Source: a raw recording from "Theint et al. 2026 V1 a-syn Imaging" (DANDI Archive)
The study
Lewy body dementias involve alpha-synuclein aggregates in cortical neurons and impaired visual perception. The authors injected primary visual cortex (V1) of Thy1-jRGECO1a mice with alpha-synuclein pre-formed fibrils, which seed aggregates, or a control solution, and imaged the awake mice through a cranial window over the following months, to test how the pathology affects spontaneous and visually evoked activity.

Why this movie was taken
It is one of many recordings, not chosen for what it shows, of spontaneous activity in front of a black screen, here 2 months after injection; the file does not say which injection this mouse got. The mouse is awake and head-fixed; the plane is in upper layers of V1. Left: fluorescence of the red calcium indicator jRGECO1a, brighter when neurons and their processes fire; it does not report aggregates. Right: same field, dF/F above each pixel's 30th percentile, 0% (black) to +83% (white), smoothed; faint flickering grain is photon noise. Pixels 1.1 µm, each panel about 410 µm wide. 150 frames, 0.4 s apart (four 10 Hz frames averaged), 0 to 59.6 s, from the middle of a longer recording. Frames rigidly aligned; motion in depth and bleaching uncorrected.

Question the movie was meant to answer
Which cells or processes in this field change brightness without a visual stimulus, when, how strongly, and do any do so together?

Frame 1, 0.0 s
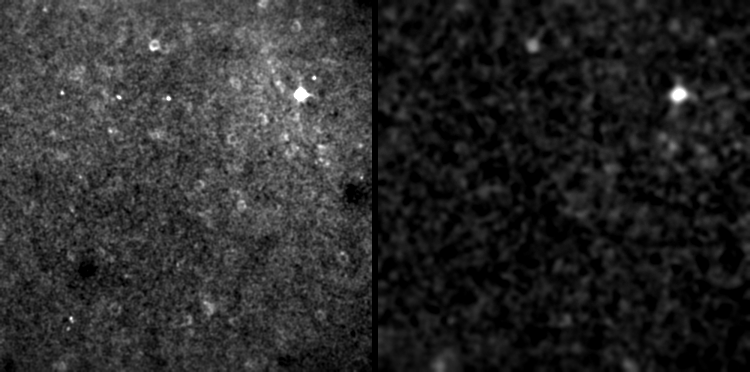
The system is the upper-layer network of mouse primary visual cortex, where Thy1-driven jRGECO1a labels a subset of excitatory neurons. When such a neuron spikes, voltage-gated channels admit calcium and the indicator brightens within tens of milliseconds. As calcium is pumped out the signal fades quickly: in Thy1-jRGECO1a lines it halves about 0.1–0.2 s after a visual response (PMC6181368). These 0.4 s frames therefore report bursts better than single spikes, and a cell bright for several frames is probably still firing. With only a black screen, activity should come from recurrent, thalamic and arousal-related input; the study asks whether seeded alpha-synuclein changes it, though this mouse's injection is unknown.

Most labelled neurons are near baseline now: faint rings, cytoplasm around indicator-poor nuclei, barely rise above noise in dF/F. The exception is one intensely bright soma, at or beyond the top of the dF/F scale, with short stubs that are probably proximal dendrites. It is well above its own baseline, so it is probably firing a burst already under way. A ringed neuron across the field and a few bodies near the field's edge are modestly raised, too little to call coordinated from one frame. Several compact bright puncta show no matching dF/F, so they are probably stable deposits, such as the lysosomal jRGECO1a known from mouse V1 (PMC4846379) or lipofuscin, rather than active processes. The dark round gaps are probably blood vessels.

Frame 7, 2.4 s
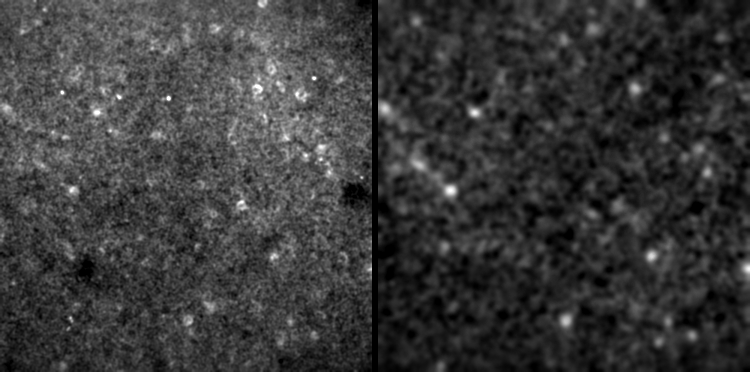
The network goes from a lull into a broader, loosely coordinated episode. The intensely bright neuron had finished its burst: its calcium signal fell steeply within 0.4 s and was back to a nucleus-sparing ring by 0.8 s, as pumps and buffers cleared calcium with no sign of renewed firing. Somata and neuropil then stayed near baseline until 1.6 s.

At 2.0 s the diffuse neuropil signal rises across the field as two neighbouring bodies flare and a few others brighten weakly. By 2.4 s that pair has largely faded while other, scattered somata light up, one with a faint oblique streak that is probably its dendrite. Different neurons thus fire within about a second of each other, perhaps recruited by shared recurrent or arousal-related input. Uncorrected depth motion could add to the field-wide change and swap some cells in or out of focus. The similar haze at 0.0 s may have been the tail of an earlier episode.

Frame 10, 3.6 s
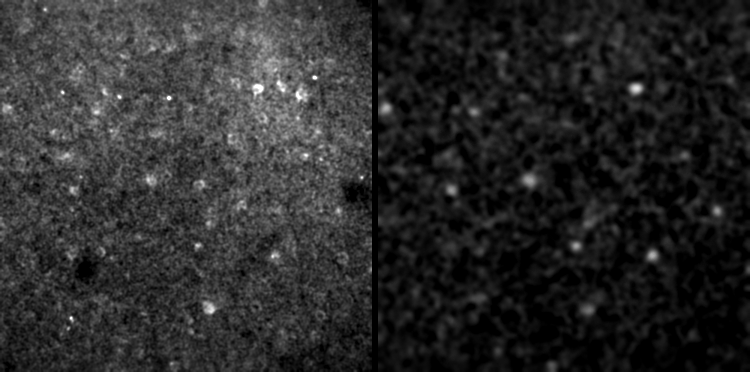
The diffuse neuropil signal subsides while individual neurons keep firing, so this looks like a staggered handover between cells rather than one synchronous burst. The lower neuron already raised at 2.4 s peaks at 2.8 s and fades by 3.6 s. A second neuron, nearer the middle of the field, rises at 2.8 s, becomes the strongest responder at 3.2 s and is almost back to baseline at 3.6 s, consistent with a brief burst; the faint streak left there may be its dendrite. Another soma switches on at 3.2 s and stays raised.

The neuron with the oblique streak holds its signal through 2.8 s and then dims, though its streak is gone by 2.8 s; because the indicator clears quickly, so slow a decline suggests continued, weakening firing. Two distant somata dip at 3.2 s and recover at 3.6 s, probably renewed spiking, perhaps from shared input. One of them, about 50 µm from the neuron that was so bright at 0.0 s, is the strongest responder in the field by 3.6 s. The stable puncta hold their brightness throughout, so a change of focus explains little of this.

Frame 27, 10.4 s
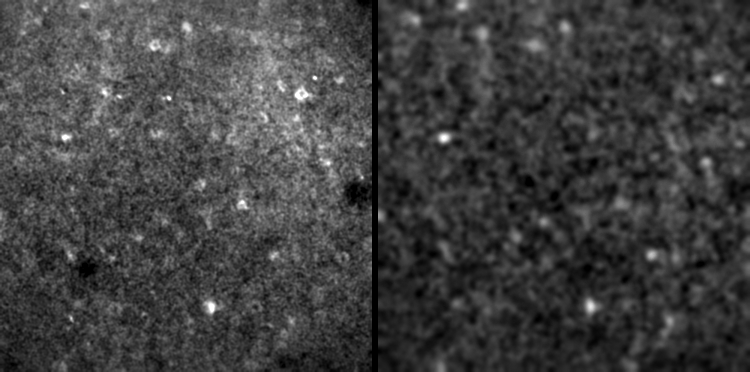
The network alternates between quiet and loosely shared activity, with many of the firing neurons changing each time. By 4.8 s the cells active at 3.6 s are back to baseline and the neuropil is nearly silent, so whatever drove that episode has lapsed. At 5.2 s nearly twenty scattered somata and compact bodies brighten together, led by one in the lower field, although neuropil rises only about 7%. At 5.6 s the soma that led at 3.6 s bursts again, close to the top of the dF/F range, and by 6.0 s neuropil is about 10% up with another scattered set. At 7.2 s most of the field is quiet again, but a few neurons near one corner are raised, one strongly, which argues for local firing. At 8.0–8.4 s two lower-field somata and the neuron that burst at 0.0 s are moderately raised.

Neuropil then climbs to about 12% by 10.0 s and 16% by 10.4 s. A soma across the field, building since 9.6 s, becomes the strongest responder, and at least one neuron raised at 3.6 s is active again. Shared arousal-related input could explain this, perhaps with movement: the normally stable puncta are dimmed or split, so brain motion probably contributes to the rise.

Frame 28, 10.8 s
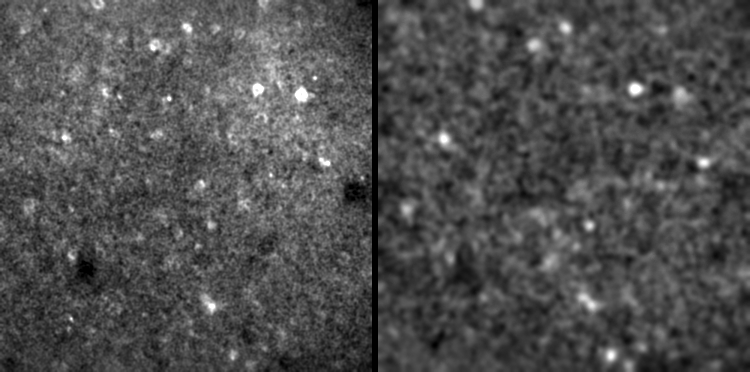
The shared episode strengthens, with neuropil now about 24% above its usual level, but many of the neurons carrying it change within 0.4 s, again a staggered handover rather than one synchronous burst. A previously faint soma beside the persistently bright ringed neuron, the cell that burst at 0.0 s, jumps to the top of the dF/F range. It had burst just as abruptly at 5.6 s in steady tissue, so a burst of spikes is the likeliest cause here too. The ringed neuron itself rises by about 60%, well beyond the surrounding neuropil, so it is probably firing as well. The neuron further down that side, only moderately raised at 10.4 s, strengthens. Two somata near the top of the field brighten together, and others across the lower half also switch on. Meanwhile the strongest responder of 10.4 s stays high, and a raised neuron in the lower field drops towards baseline.

The raised neuropil is consistent with ongoing shared input. Some of the turnover may still be depth motion, because several stable puncta remain dimmer than usual. The bright lower neuron becomes elongated, which could be its dendrite, an adjoining cell or a shift in focus.

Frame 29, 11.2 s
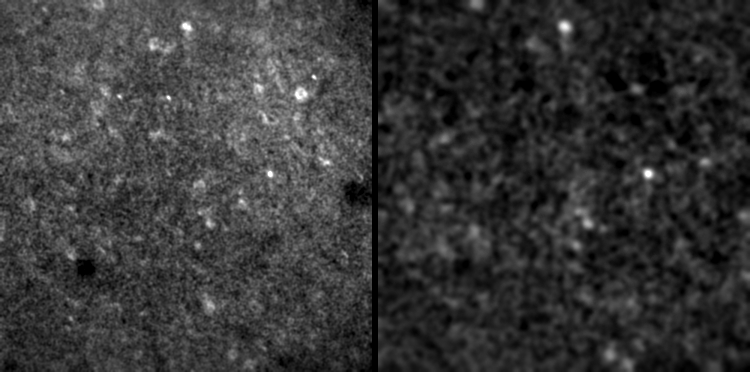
The shared episode eases rather than ends: within 0.4 s the neuropil signal falls from about 24% to 13% above its usual level and most neurons raised at 10.8 s dim together, suggesting their common drive has weakened. The soma beside the ringed neuron drops from the top of the dF/F range to a weak remnant. Clearance after a brief burst is enough to explain this, because the indicator halves within about 0.1–0.2 s in Thy1 lines (PMC6181368) and the same cell fell just as fast after its burst at 5.6 s. The ringed neuron also falls and its ring is visible again. Several normally stable puncta are still dimmed, one by about half, so a focus shift may exaggerate individual falls.

One soma near the top of the field stays strongly raised, so at least that neuron probably kept firing. A compact spot, weak before, becomes one of the strongest signals. With no nucleus-sparing ring, it could be an active dendrite in cross-section or a deposit entering focus; one frame cannot decide.

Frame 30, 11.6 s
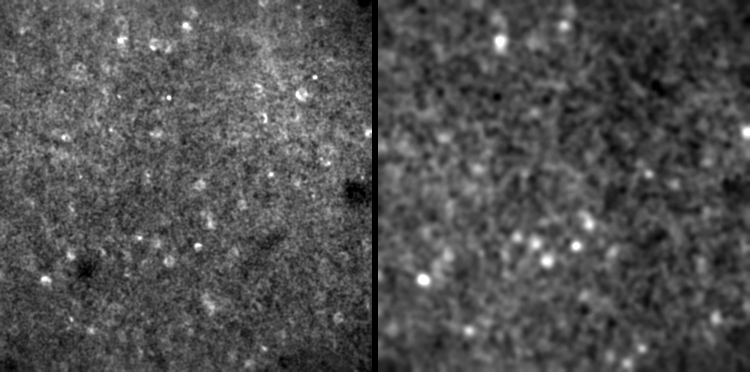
The signal rebounds within 0.4 s, but brain motion probably supplies much of it, so this is weak evidence for a new network volley. Neuropil returns to about 26% above its usual level, most strongly in the lower half, and a loose cluster of four or five compact bodies there rises together, along with a very strong one beyond the nearby vessel, one near the top of the field and one at its edge. Shared input could recruit them, but the vessel's dark gap blurs, a new dark patch appears lower in the field, two stable puncta have lost about half their brightness and the ringed neuron becomes a crescent, as expected if the focal plane has moved to a different depth. Several newly bright bodies lack a nucleus-sparing ring and could be somata, dendrites or deposits entering focus.

The soma near the top that stayed raised at 11.2 s is only beginning to ease, so it is probably still firing. The compact spot has dimmed but remains well above its surroundings, so it could be either an active process losing calcium or a deposit leaving focus.

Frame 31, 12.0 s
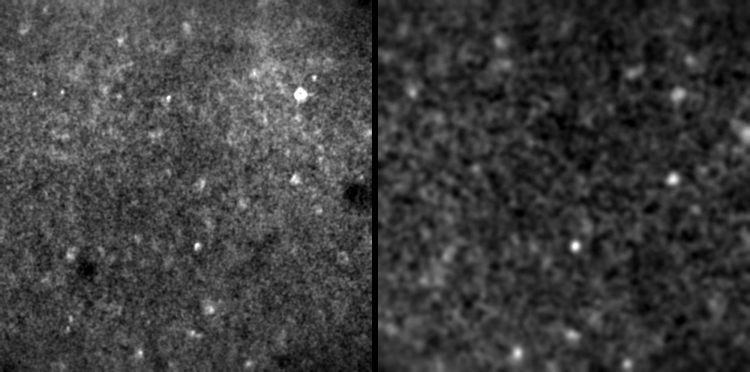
The apparent rebound fades within 0.4 s, which strengthens the case that brain motion produced part of it, although the network has not gone quiet: neuropil falls from about 26% but remains about 16% above its usual level. The lower-field cluster dims almost together and the very strong body beyond the vessel nearly disappears even from the raw fluorescence. Clearance of this fast indicator could produce such falls, so speed alone cannot separate firing from motion. The better sign is in the stable puncta, several of which are dim while others appear, so the focal plane has shifted again.

The ringed neuron brightens by about half against this falling background, and its whole body fills with signal as it did at 0.0 s, so it is probably firing. One compact spot from the cluster stays strong. It has no visible ring, so it could be an active process, a small soma or a deposit still in focus. A soma below the ringed neuron and two bodies low in the field also brighten. They are candidates for local firing, but they too could have moved into focus.

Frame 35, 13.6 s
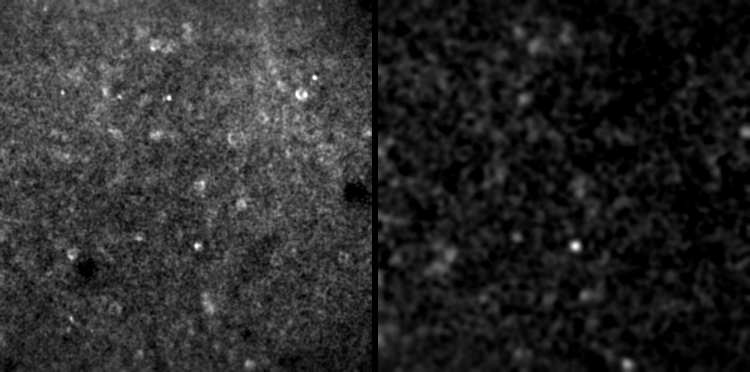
The ringed neuron fires a strong burst within a network that is still raised. Its dF/F reaches the top of the range at 12.4 s, holds through 12.8 s, eases to about 60% at 13.2 s and is near baseline by 13.6 s. The indicator clears within a fraction of a second, so this plateau implies repeated spikes over about a second. Its dark nucleus is lost in the glare of the bright cytoplasm and reappears as the burst ends.

Neuropil stays 14–15% up and reaches about 19% at 13.2 s, when a neuron near the top of the field and a body at the field's edge flare together; both fade by more than half by 13.6 s. Neuropil has thus been raised for just over 3 s, the longest and strongest shared elevation so far. The puncta stay dim throughout, so movement of the mouse is a plausible link: it would shift the brain, and in other V1 recordings about a quarter of excitatory neurons respond to running even in darkness (PMC5030095). Running was not reported here.

At 13.6 s neuropil falls back to an ordinary level and rings and several puncta sharpen, suggesting tissue nearer its usual depth. The compact spot, weaker at 12.4–12.8 s, is strong again; firing or a change of focus could explain that.

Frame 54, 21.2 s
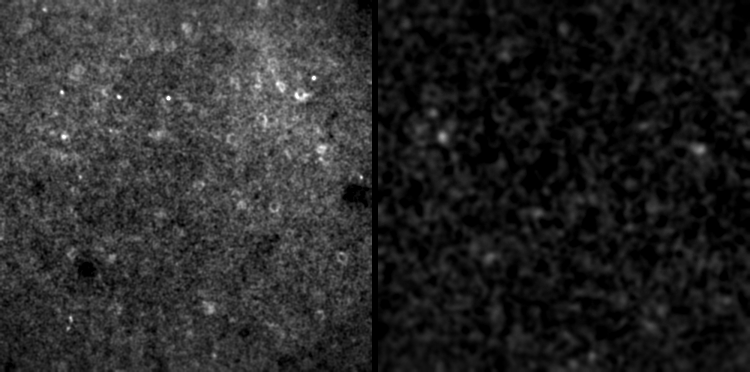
The ringed neuron bursts once more as the long shared elevation ends, and the network then drops into its deepest lull so far. The burst reaches the top of the dF/F range at 14.0 s and weakens through 14.4 and 14.8 s, when a neighbour above it is also raised. The compact spot fades by 14.4–14.8 s as the puncta regain their full brightness, so the brain is probably moving less. Neuropil falls to about 11% below its usual level at 16.4–16.8 s, lifts at 17.2 s and sinks again from 18.0 to 19.2 s, as expected when shared drive is low.

At 19.6–20.0 s neuropil rises by up to 10%. At 20.0 s the ringed neuron, a compact body about 65 µm away with an oblique row of beads, and a soma some 260 µm across the field are raised together. Because the puncta hold steady, firing on shared input is more plausible here than at 11.6 s. The beads are probably a dendrite. By 21.2 s neuropil and the ringed neuron have subsided, while the distant soma stays raised and the compact body at the beads' upper end keeps a signal of its own, so it is probably a separate neuron and the beads' parent.

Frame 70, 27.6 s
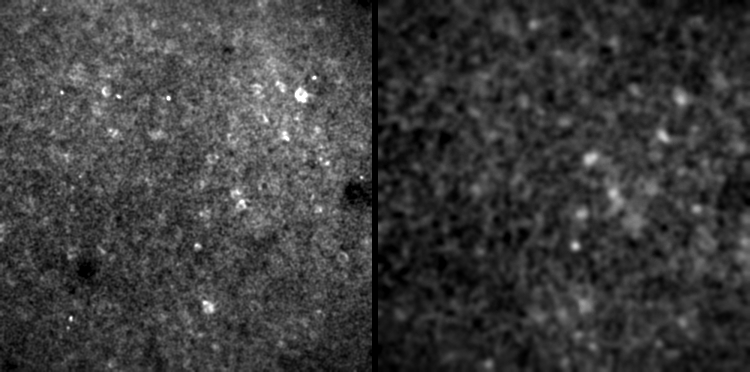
The lull gives way to a strong burst in the ringed neuron, followed by staggered activity in other cells. At 21.6 s the compact body at the head of the beads flares first, with a bead, while the ringed neuron is only weakly raised, so those beads are probably its dendrite. The ringed neuron's jRGECO1a signal is high at 22.4 s and exceeds the dF/F range at 22.8 and 23.2 s while neuropil rises only modestly and the main puncta hold steady, so firing is convincing. The soma across the field is raised with it at 22.4–23.2 s, and the compact body joins at 23.2 s, the same three cells as at 20.0 s. A faint streak now runs from the ringed neuron towards the compact body; it could be a dendrite of either.

By 24.0–24.4 s most cells are back to baseline, as expected from clearance after firing. At 25.6 s the ringed neuron, one nearer the top and one mid-field brighten; at 26.4 s the mid-field cell stays bright with a neighbour below, and both are near baseline at 26.8 s. By 27.6 s neuropil rises about 15% across the field and a mostly different, scattered group is active. The puncta are steady, so shared input is the likelier cause.

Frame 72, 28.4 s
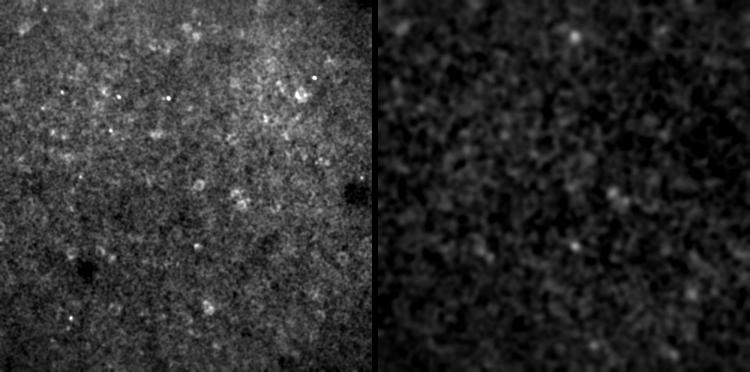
The loosely shared episode peaks and then eases within 0.8 s, with individual neurons again carrying it at different times. One member of a mid-field pair of adjacent somata strengthens sharply at 28.0 s while its partner rises less. Its nucleus-sparing ring stays recognisable, so a short burst of spikes is plausible. An elongated soma below the ringed neuron also stays raised, while another neuron active at 27.6 s is fading, and the ringed neuron itself is up by about half. About twenty cells and compact bodies are raised at once, among the widest co-activity so far.

By 28.4 s neuropil falls from about 17% to 7% above its usual level and these cells dim together, the pair keeping a weak remnant consistent with residual calcium. The puncta hold their brightness across the fall, so weaker shared drive is a better explanation than a change of focus. A soma near the top brightens against this decline, making it a candidate for independent firing. The compact spot below the pair, the one bright at 13.6 s, peaks with it and fades. Because the tissue is steady this time, it is more likely an active process or small soma than a deposit passing through focus.

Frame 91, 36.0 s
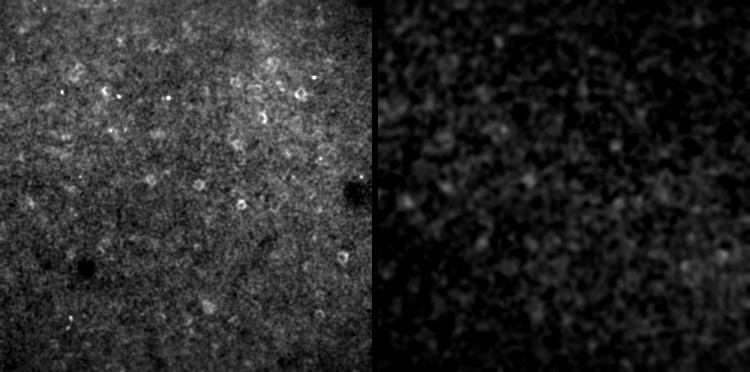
The ringed neuron fires together with a neighbour about 50 µm away, and later bursts without it. The neighbour leads, already about half-way up the dF/F range at 29.2 s, and both exceed the range at 29.6 s while neuropil rises only about 8% and the puncta hold steady. At 31.2 s the neighbour bursts again, with the ringed neuron up by about 40%. At 32.8–33.2 s the ringed neuron alone exceeds the range for two frames, with the neighbour weak. Common local input or direct coupling could recruit the pair, but the neighbour also burst at 3.6 and 5.6 s with the ringed neuron near baseline, so the link is loose and chance is not excluded.

Between these bursts other cells fire in turn. At 32.0 s a soma across the field, beside a row of stable puncta, and another low in the field burst; the former fires again at 35.6 s. At 33.6–34.0 s the ringed neuron is still raised by about 40% among a different scattered set, probably the weaker tail of its burst. By 36.0 s rings are crisp, no cell stands out and neuropil is at an ordinary level: visible cells, little firing.

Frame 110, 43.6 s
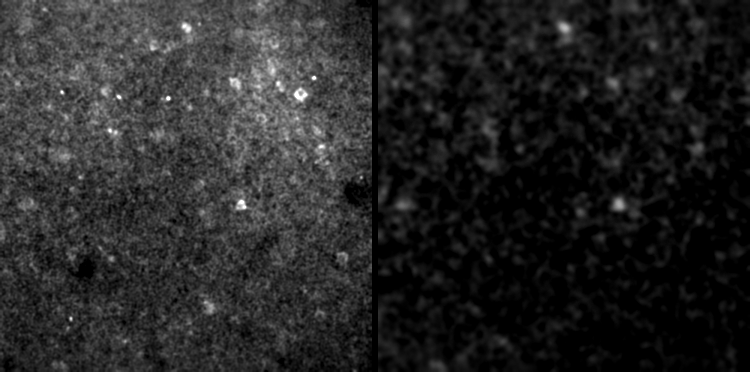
The network swings between near-silence and brief bursts led by the ringed neuron and the soma near the vessel, about 65 µm from it, that heads the row of beads. Three or four lower-field bodies are modestly raised at 37.2 s, and at 38.0 s neuropil sinks to about 12% below its usual level. At 38.8 s it jumps to 10% above. The ringed neuron exceeds the dF/F range, with the vessel-side soma and the soma across the field each up by about half. At 39.2 s the vessel-side soma takes the lead, near the top of the range, as the ringed neuron falls. These three also fired together at 20.0 and 23.2 s, so common input may recruit them repeatedly.

By 40.0–40.8 s neuropil is almost silent again. The vessel-side soma fires at 41.2–41.6 s while the ringed neuron is only weakly raised, so the two are not locked; a faint streak leaving it is probably its dendrite. After another low at 42.4 s, broken only by a soma at the field's edge, both cells burst together at 43.2 s.

At 43.6 s both have dropped. A mid-field neuron brightens, and one near the top, active since 43.2 s, persists. The main puncta hold steady, so firing is plausible.

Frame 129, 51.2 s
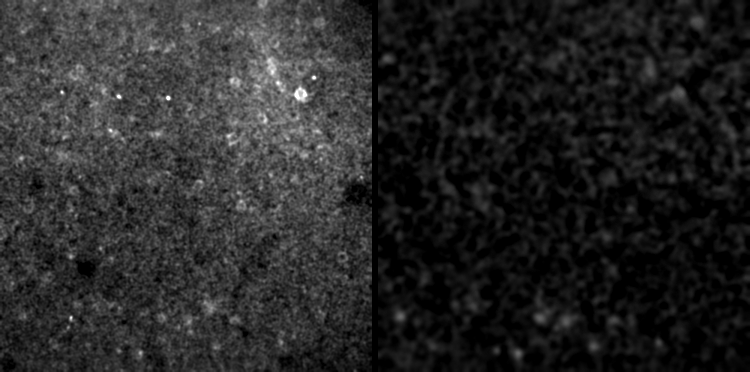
Sparse firing passes from cell to cell around the quietest moment so far. At 44.0–44.4 s a soma far across the field bursts to near the top of the dF/F range, and at 44.8 s neuropil drops about 9% below its usual level. Steady main puncta favour a real pause in population input.

The ringed neuron is moderately raised at 46.0 s and still so at 46.4 s, when the soma near the vessel, its partner at 43.2 s, reaches the top of the range and the soma beside the row of puncta is also active. All are weaker by 47.2 s. At 48.0 s one mid-field soma is active on a silent background, and at 48.4 s neuropil falls to about 13% below its usual level, the lowest so far. At 48.8–49.2 s a soma about 75 µm from the ringed neuron is the clearest responder, so the two are active in turn.

At 50.0 s three widely separated compact bodies, two of them at the field's edge, brighten strongly while neuropil is only slightly raised. None shows a clear ring, so entry into focus remains possible. All are gone at 50.4 s as neuropil dips again. By 51.2 s neuropil has recovered to a little above its usual level, the ringed neuron is weakly raised and a different, weak group is active near the lower border, again suggesting turnover.

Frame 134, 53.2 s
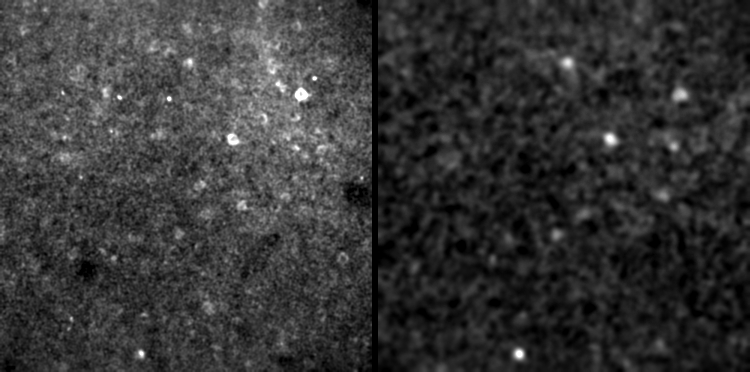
After a mild low, the network abruptly enters a shared episode in which several distant neurons brighten within a single 0.4 s frame. From 51.6 to 52.8 s only weak, short-lived local signals appear; neuropil is a few per cent below its usual level at 52.4 s and slightly above it at 52.8 s.

At 53.2 s neuropil rises broadly, by about 11%, while the ringed neuron, a soma about 90 µm away, another near the top and a compact body near the lower border brighten together. The soma 90 µm away is not the cell that was active at 48.8 s. It is only a faint trace at 52.8 s, is now among the strongest signals and keeps a dark nucleus, so a spike burst is plausible. The ringed neuron rises by about 60%. Common recurrent or arousal-related input could recruit them all. The main puncta hold their brightness, which favours firing, but a dark oblique gap opens lower in the field, so a small shift of the plane may add to the rise.

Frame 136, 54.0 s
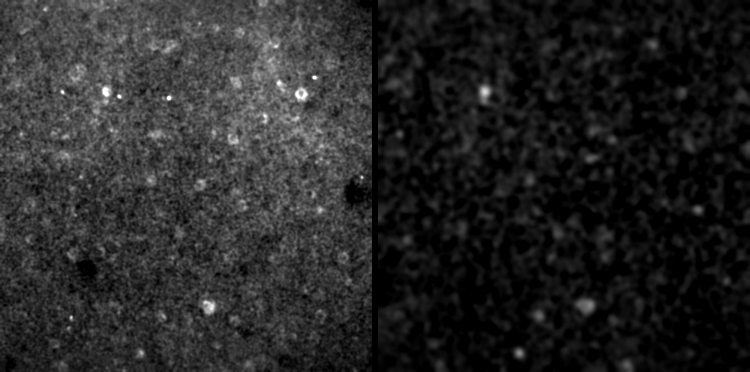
The shared episode ends within about 0.8 s, and firing passes to other neurons, again a staggered handover. By 53.6 s neuropil has dropped across the field, and the soma near the top and the ringed neuron keep only weak remnants. The soma about 90 µm away fades more gradually, moderately raised at 53.6 s and weak by 54.0 s. Its ring stays visible throughout and the indicator itself clears faster than this, so it probably fired a few more spikes as it wound down. The lower-border body also fades to a moderate remnant.

Meanwhile a soma across the field, beside a row of stable puncta, rises at 53.6 s and becomes the strongest responder at 54.0 s. It is the cell that burst at 32.0 and 35.6 s. Its neighbouring puncta mostly hold, so a local burst is plausible. A lower-field neuron and a weaker neighbour rise by 54.0 s, too modestly to show coupling.

The oblique gap fades and rings become easier to see, so the plane may have shifted slightly back. The puncta change little, however, so a loss of shared drive probably accounts for most of the fall.

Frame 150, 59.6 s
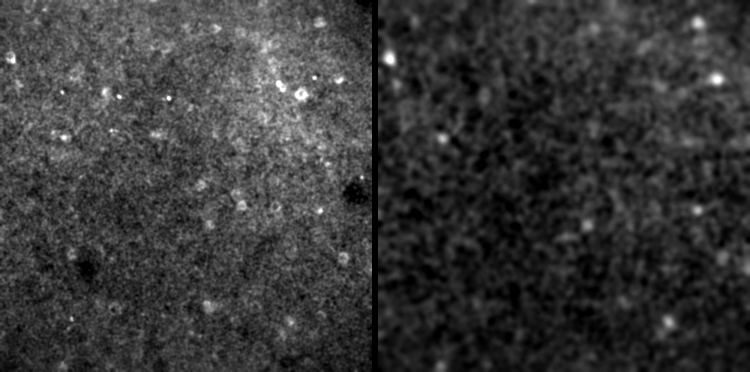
The network passes through a mild low and then a series of shared rises, carried by changing sets of neurons. The soma beside the stable puncta is back to baseline by 54.8 s, and neuropil is slightly below its usual level at 55.2 s. At 56.8 s it rises about 9% with two mid-field bodies. At 57.6 s a soma near the field's edge and a compact body further in lead, and at 58.0 s one of the 56.8 s cells bursts alone.

At 58.4 s the soma near the vessel and the soma across the field brighten together with two or more others. These two also rose together at 20.0, 23.2 and 38.8–39.2 s, but this time the ringed neuron stays at baseline. At 59.2–59.6 s neuropil rises to about 12% as about five separated bodies brighten, two of them strongly.

Shared recurrent or arousal-related input is plausible because the main puncta hold. The ringed neuron dims to a crescent at 58.8 s and recovers at 59.6 s with a dF/F of about 30%, so slight depth motion may contribute. A different compact body near the vessel is raised at 54.0, 57.6 and 59.6 s. Some cells thus recur in changing combinations, and with the injection unknown this minute cannot reveal any alpha-synuclein effect.

